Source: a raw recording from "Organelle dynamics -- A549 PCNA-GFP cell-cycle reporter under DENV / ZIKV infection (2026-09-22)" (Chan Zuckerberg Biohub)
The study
Live A549 human lung adenocarcinoma cells, endogenously tagged with PCNA-GFP, were left uninfected or infected with Dengue or Zika virus at MOI 5 (70,000 cells seeded per well) and imaged in 3D on the mantis label-free and light-sheet microscope. PCNA-GFP is a cell-cycle reporter that marks DNA replication foci in S phase.

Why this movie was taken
It is one of 28 fields of the Zika well, part of a collection comparing organelle and cell-cycle dynamics across uninfected (C2), Dengue (C3) and Zika (C4) wells. It was not chosen for what it shows and may be uneventful. Left panel: PCNA-GFP fluorescence (white), a projection that may not span the whole cell depth, with gamma 0.55 and fixed contrast; the brightest parts can saturate. Right panel: label-free phase of the same field, one plane. There are 91 frames, 30 min apart, from 3 h to 48 h after infection; 0.227 µm per pixel. No channel reports which cells are infected. Bleaching, drift and focus are uncorrected. Fields of one well can overlap, so they are not independent replicates.

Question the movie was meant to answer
How do the PCNA signal, cell-cycle behaviour and appearance of cells in a Zika-exposed well behave over the filmed period, and do they differ from the uninfected and Dengue wells?

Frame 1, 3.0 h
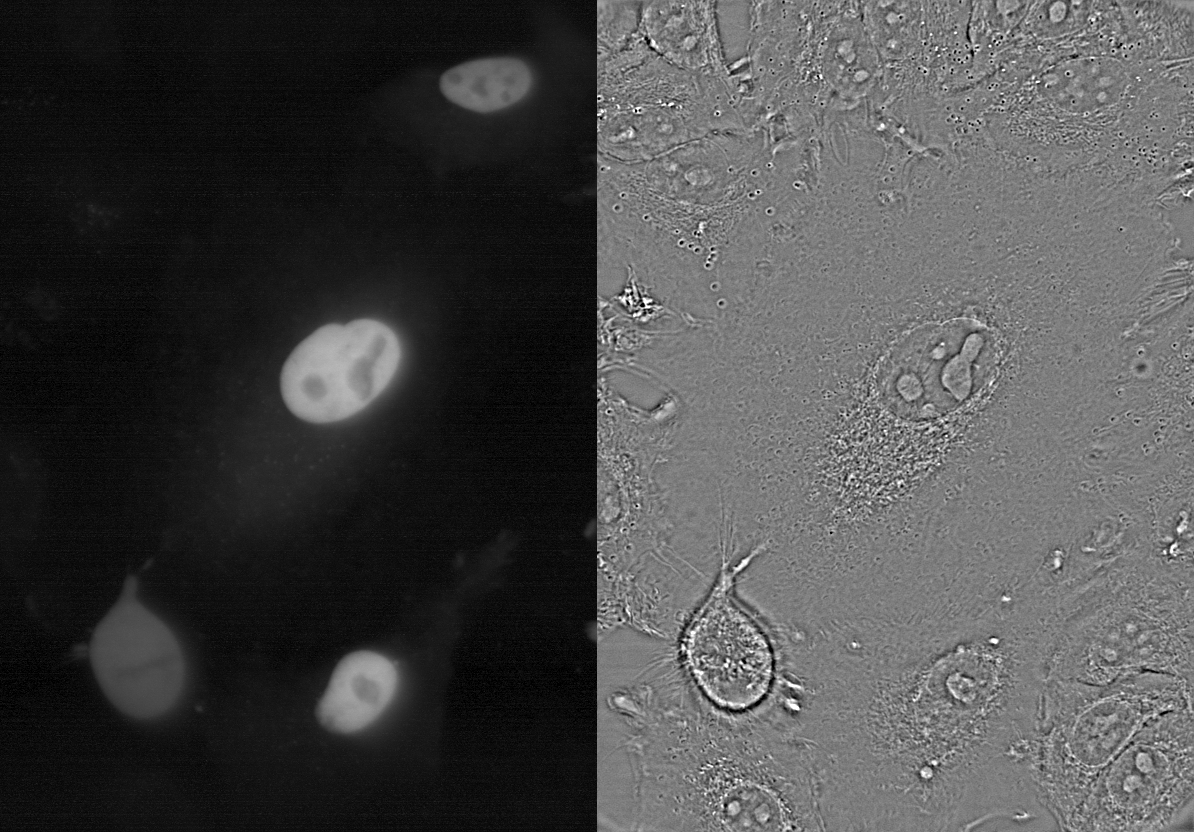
These A549 lung carcinoma cells carry GFP on their own PCNA, the sliding clamp that encircles DNA and tethers polymerases at replication forks. PCNA normally fills the nucleoplasm in G1 and G2, gathers into foci where DNA is being copied in S phase, and disperses through the cell once the nuclear envelope breaks down in mitosis. Zika is an RNA virus that replicates on remodelled ER membranes in the cytoplasm, so any effect on this nuclear reporter would be indirect, through cell-cycle control, stress or death.

At 3 h, probably before much viral protein has accumulated, the cells look healthy and are cycling. Three interphase nuclei hold smooth PCNA that is excluded from the nucleoli and shows no clear foci, so they are probably in G1 or G2, although very fine early-S foci could be missed. The large central cell is spread thinly, with granular organelles packed to one side of its nucleus. The rounded, teardrop-shaped cell is in mitosis, probably metaphase: PCNA fills the whole cell except a dark bar, where an edge-on plate of condensed chromosomes excludes it, and retraction fibres still anchor it. Many neighbours seen in phase have little or no PCNA-GFP, so the reporter follows only a subset. Nothing here identifies infected cells.

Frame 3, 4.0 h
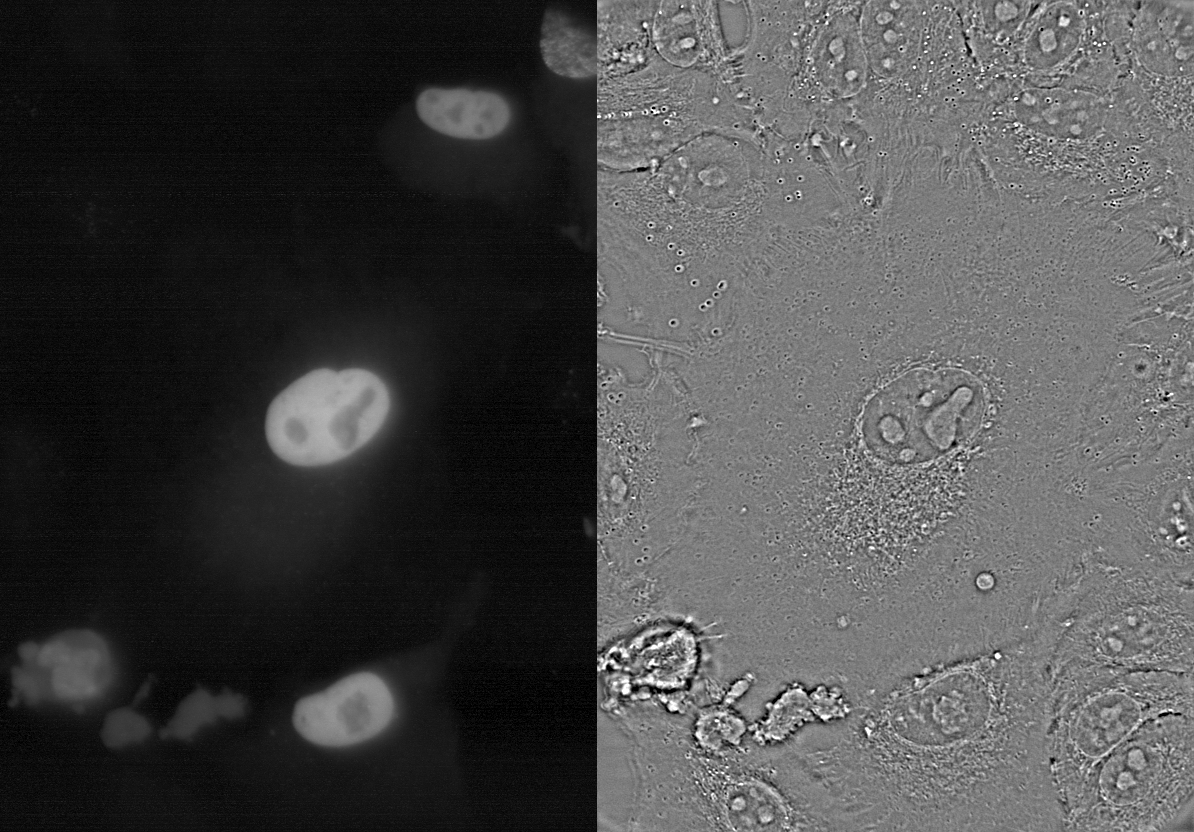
The mitotic cell leaves mitosis roughly. Within half an hour of showing its metaphase-like plate, its surface is blebbing and several smaller pieces lie beside it, and by 4 h these are separate clumps. Inside the main body PCNA is no longer even: a brighter, lobed mass stands out against a dimmer surround. A nuclear envelope re-forming around chromatin and importing PCNA would explain this, and blebbing is common as the cortex relaxes after anaphase. The pieces contain PCNA but no such bright mass, so they are probably cytoplasm pinched off without chromosomes. Apoptosis could also break a cell into blebs, so its survival is not yet certain. No clean pair of daughters is visible, and Zika is an unlikely direct cause so early.

The other cells carry on. The central cell's nucleus and organelles move about 10 µm toward this cell, and the lower PCNA-positive nucleus broadens, probably as its cell spreads. A nucleus entering at the upper edge has mottled PCNA, suggesting replication foci and S phase.

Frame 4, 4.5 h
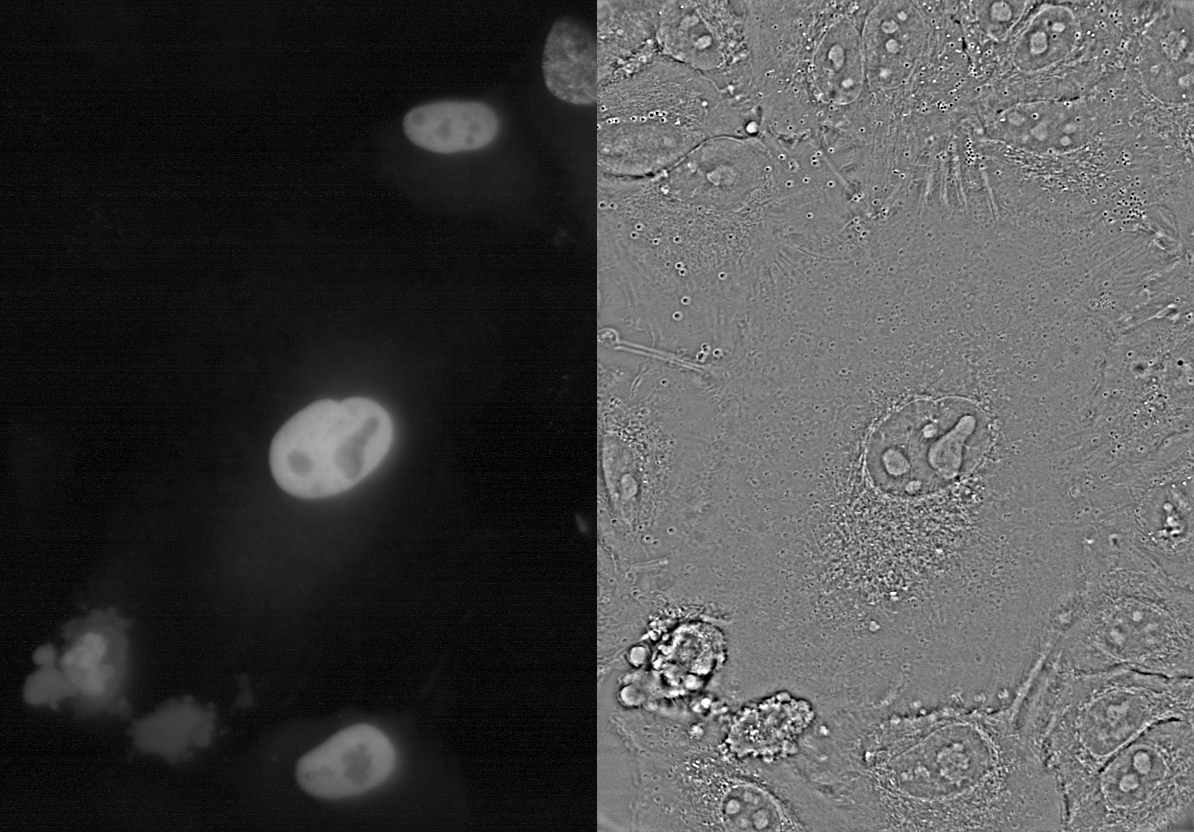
The cell leaving mitosis is still blebbing while its nucleus takes shape. Its main body loses its smoother outline and the PCNA inside condenses into distinct, brighter lumps within a dim, ragged surround, as expected if separate chromatin masses are regaining an envelope and importing the clamp. Round blebs persist alongside, and the elongated outlying fragment is now more compact and holds PCNA without a bright core, consistent with a nucleus-free piece of cytoplasm. Greater thickness could add to the brightness of the lumps, and early apoptosis is not fully excluded. The pieces keep PCNA-GFP, so they have not lysed, and no neighbour has clearly engulfed one.

The living cells are mainly migrating. The central nucleus advances about 7 µm with its organelle cluster still ahead of it, and the lower PCNA-positive nucleus moves about 11 µm the same way, drawing its cell's beaded edge back from the central cell. The upper nuclei shift only 3–4 µm, so this is not just stage drift.

The upper-edge nucleus stays mottled, consistent with ongoing S phase; the other nuclei remain smooth.

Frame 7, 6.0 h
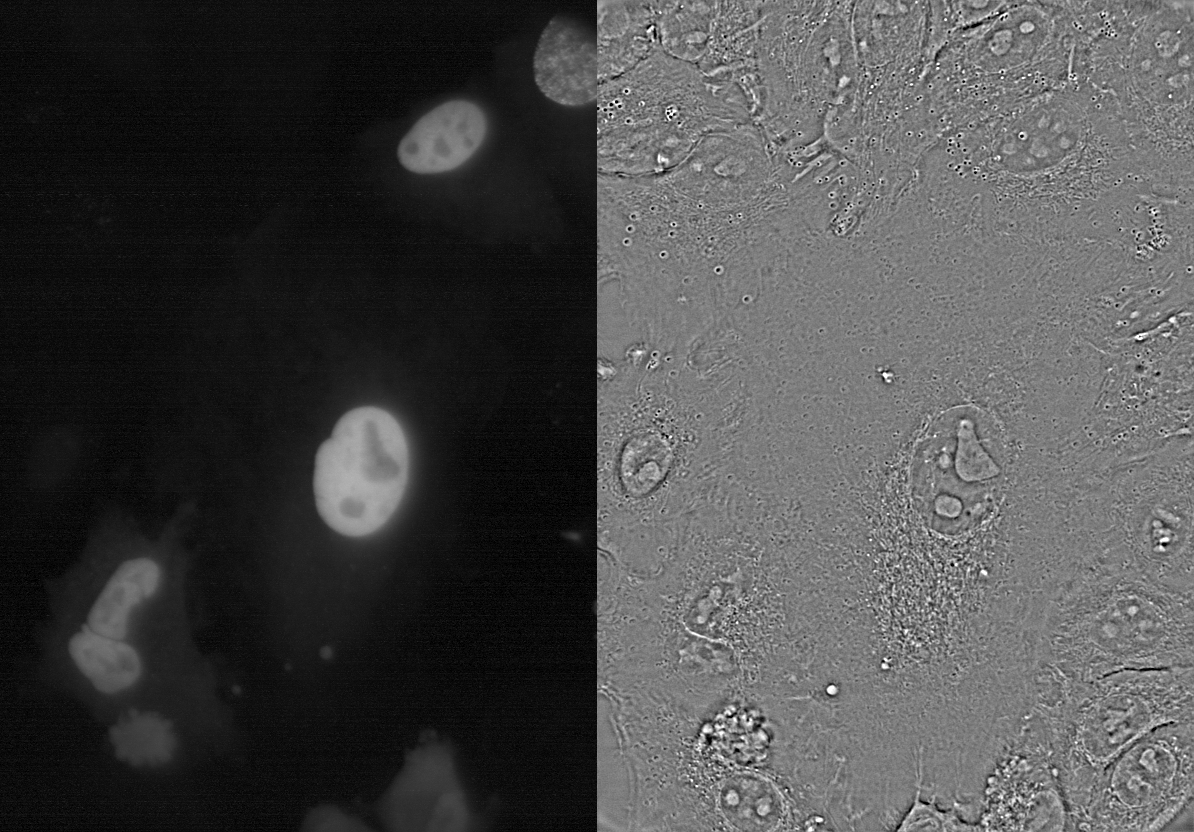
The blebbing mitotic cell survives and re-forms its nuclei, so its blebbing belonged to a rough mitotic exit. By 5 h its PCNA has gathered into a lobed nuclear mass as it respreads, and by 5.5 h two closely apposed nuclei have clear outlines and regained nucleoli. Renewed nuclear import explains the PCNA return. The nuclei appear to share one cytoplasm, suggesting failed cytokinesis, although the thin line between them could be a cell boundary. The knobbly neighbouring piece has PCNA but no visible nucleus; it may be a pinched-off cytoplast, as if the furrow cut off cytoplasm instead of separating the two chromosome sets.

The lower PCNA-positive cell also enters mitosis: by 5 h it has rounded on retraction fibres and its PCNA has spread throughout, except for a dark bar that marks the chromosome plate, so its earlier smooth nucleus was probably in G2. It blebs as two masses at 5.5 h and is flattening by 6 h, consistent with division, though the frame edge hides the outcome. The central nucleus turns and shifts with its nucleoli, and the upper-edge nucleus remains mottled, consistent with S phase.

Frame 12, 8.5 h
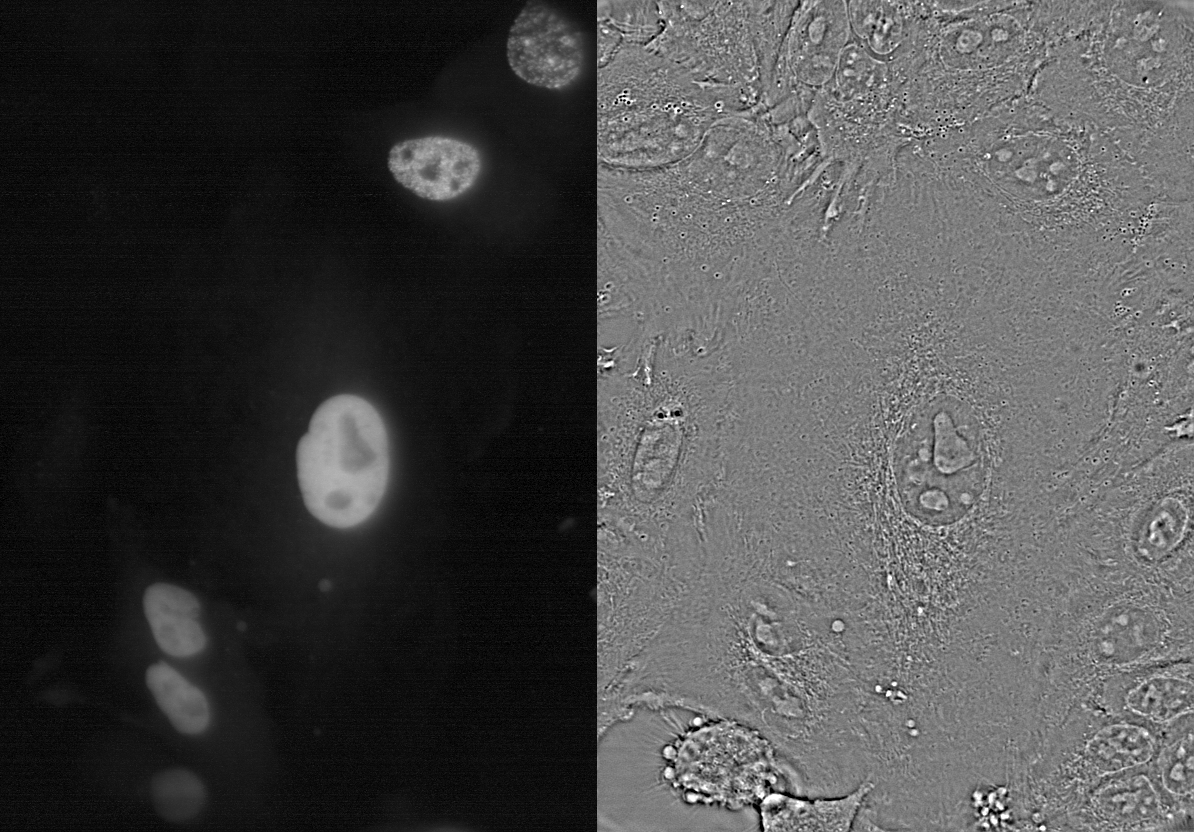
The PCNA-positive cell just below the upper-edge nucleus starts copying its DNA. Its PCNA is smooth at 6 h, breaks into bright clusters by 6.5 h and stays mottled to 8.5 h, so the clamp has probably loaded onto replicating chromatin. This nucleus was therefore in late G1, not G2. The upper-edge nucleus has more distinct, separate foci than before, consistent with progress further into S phase.

The sister nuclei move apart and become more oval while still apparently sharing one dim cytoplasm, strengthening the case for a binucleate cell. Their smooth PCNA fits G1. The knobbly piece persists and looks round and smooth by 8.5 h, perhaps because it relaxed or left focus.

Cells without visible PCNA-GFP also cycle: one at the upper border shows a plate-like chromosome array at 7 h and soon flattens. Another, below the sisters, rounds by 8 h and blebs by 8.5 h; that could be mitotic exit or death. The central nucleus shows no foci, while its organelles spread further around it.

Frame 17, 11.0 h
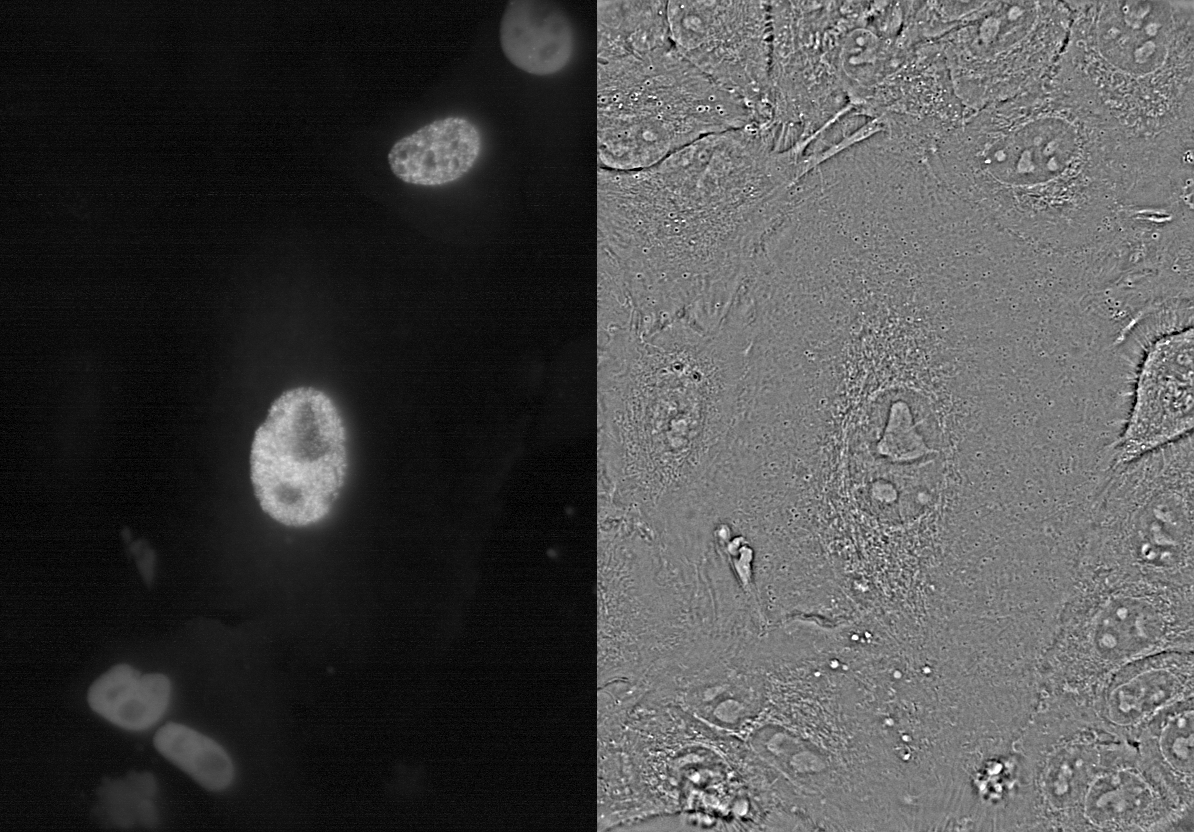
The large central cell starts copying its genome. Its PCNA is smooth at 8.5 h, faintly speckled at 9 h and packed into many fine foci by 9.5 h, as expected when clamps load at early-firing origins. This places the nucleus in late G1 before, and the foci persist to 11 h.

The upper-edge nucleus finishes the bulk of S phase: its foci become fewer and stand out more by 10.5 h, the late-replication pattern, then give way at 11 h to smooth PCNA with only a few pinpoint specks, as clamps unload, presumably at the S/G2 boundary. Its replication spanned at least 6.5 h. The nucleus below it remains mottled, so still in S. These cells show no sign of a block to S-phase entry or completion, though their infection status is unknown.

The sister nuclei stay smooth and migrate together; one becomes notched. The rounded cell below them flattens by 9 h, favouring survival. The PCNA-positive piece now coincides with a ringed body in that cell, then turns ragged by 10.5 h, possibly engulfed and being degraded, though simple overlap remains possible.

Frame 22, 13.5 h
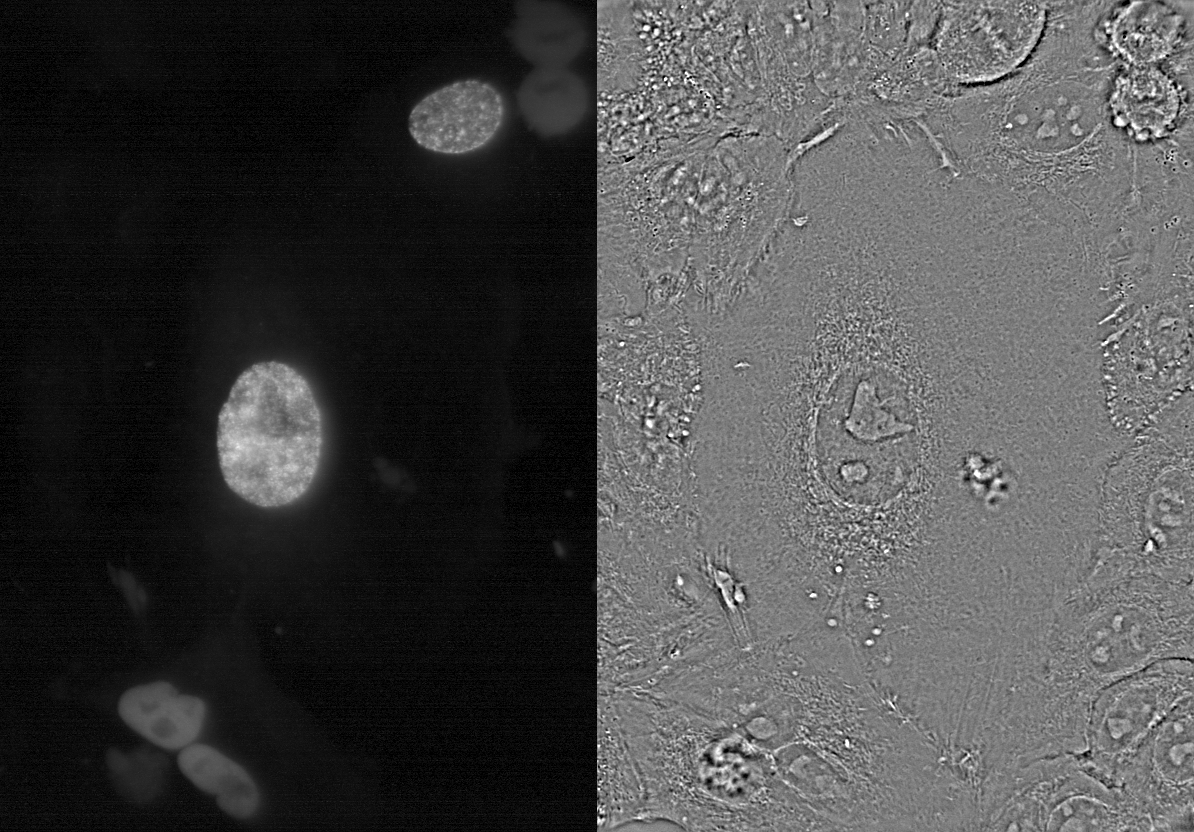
The upper-edge cell divides, confirming that its smooth PCNA meant G2. By 13 h its nucleolar shadows have gone, consistent with prophase, and by 13.5 h PCNA fills two rounded, blebbing daughters, each crossed by a dark chromosome band, about 2.5 h after the bulk of its foci disappeared. Several dim or PCNA-negative cells along the left and upper borders also round up on retraction fibres, bleb in pairs and flatten, so mitosis remains common at this time. None of this shows whether these cells are infected.

The nucleus below that pair keeps replicating; its coarse patches give way to finer, more evenly spread specks and its nucleolar gaps close, a move from early toward mid S. The central nucleus enlarges slightly and its fine foci merge into coarser patches, suggesting progress toward mid S, while the sister nuclei stay smooth, consistent with G1.

A weakly fluorescent cluster of fragments travels about 70 µm in 2.5 h, near 0.5 µm per minute, across the central cell's thin lamella toward its nuclear region. This is probably cell debris carried by actin flow on the surface or, if engulfed, by microtubule motors.

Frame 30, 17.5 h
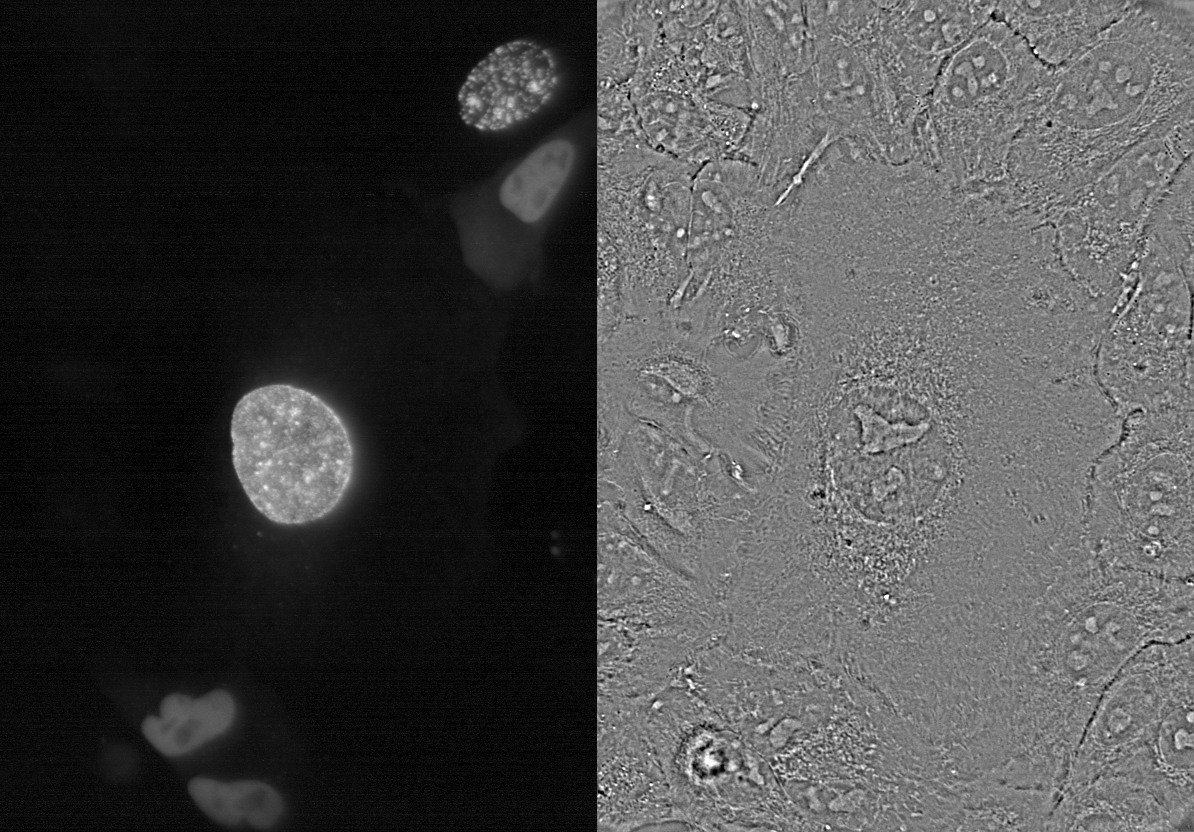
The two replicating nuclei move into later stages of S phase. In the central nucleus, the broad PCNA patches give way from about 16 h to a bright rim and scattered discrete foci by 17.5 h, the mid-S pattern in which heterochromatin at the nuclear edge replicates. The nucleus also widens. The upper nucleus, replicating since about 6.5 h, concentrates its PCNA into fewer, larger, brighter foci by 17 h, typical of late S, so its forks are still progressing after about 11 h.

A daughter of the 13.5 h division flattens and migrates toward the central cell, extending ragged protrusions at 15 h that become a broad lamella. Its smooth nuclear PCNA and visible nucleoli fit G1. The sister nuclei separate further and remain smooth; one is more lobed.

The debris cluster reaches the central nuclear region at 14 h and is no longer distinct by 15.5 h, perhaps dispersed or degraded. The ringed body below the sisters compacts while its PCNA-GFP dims, consistent with engulfment and digestion. No infection-specific change is evident.

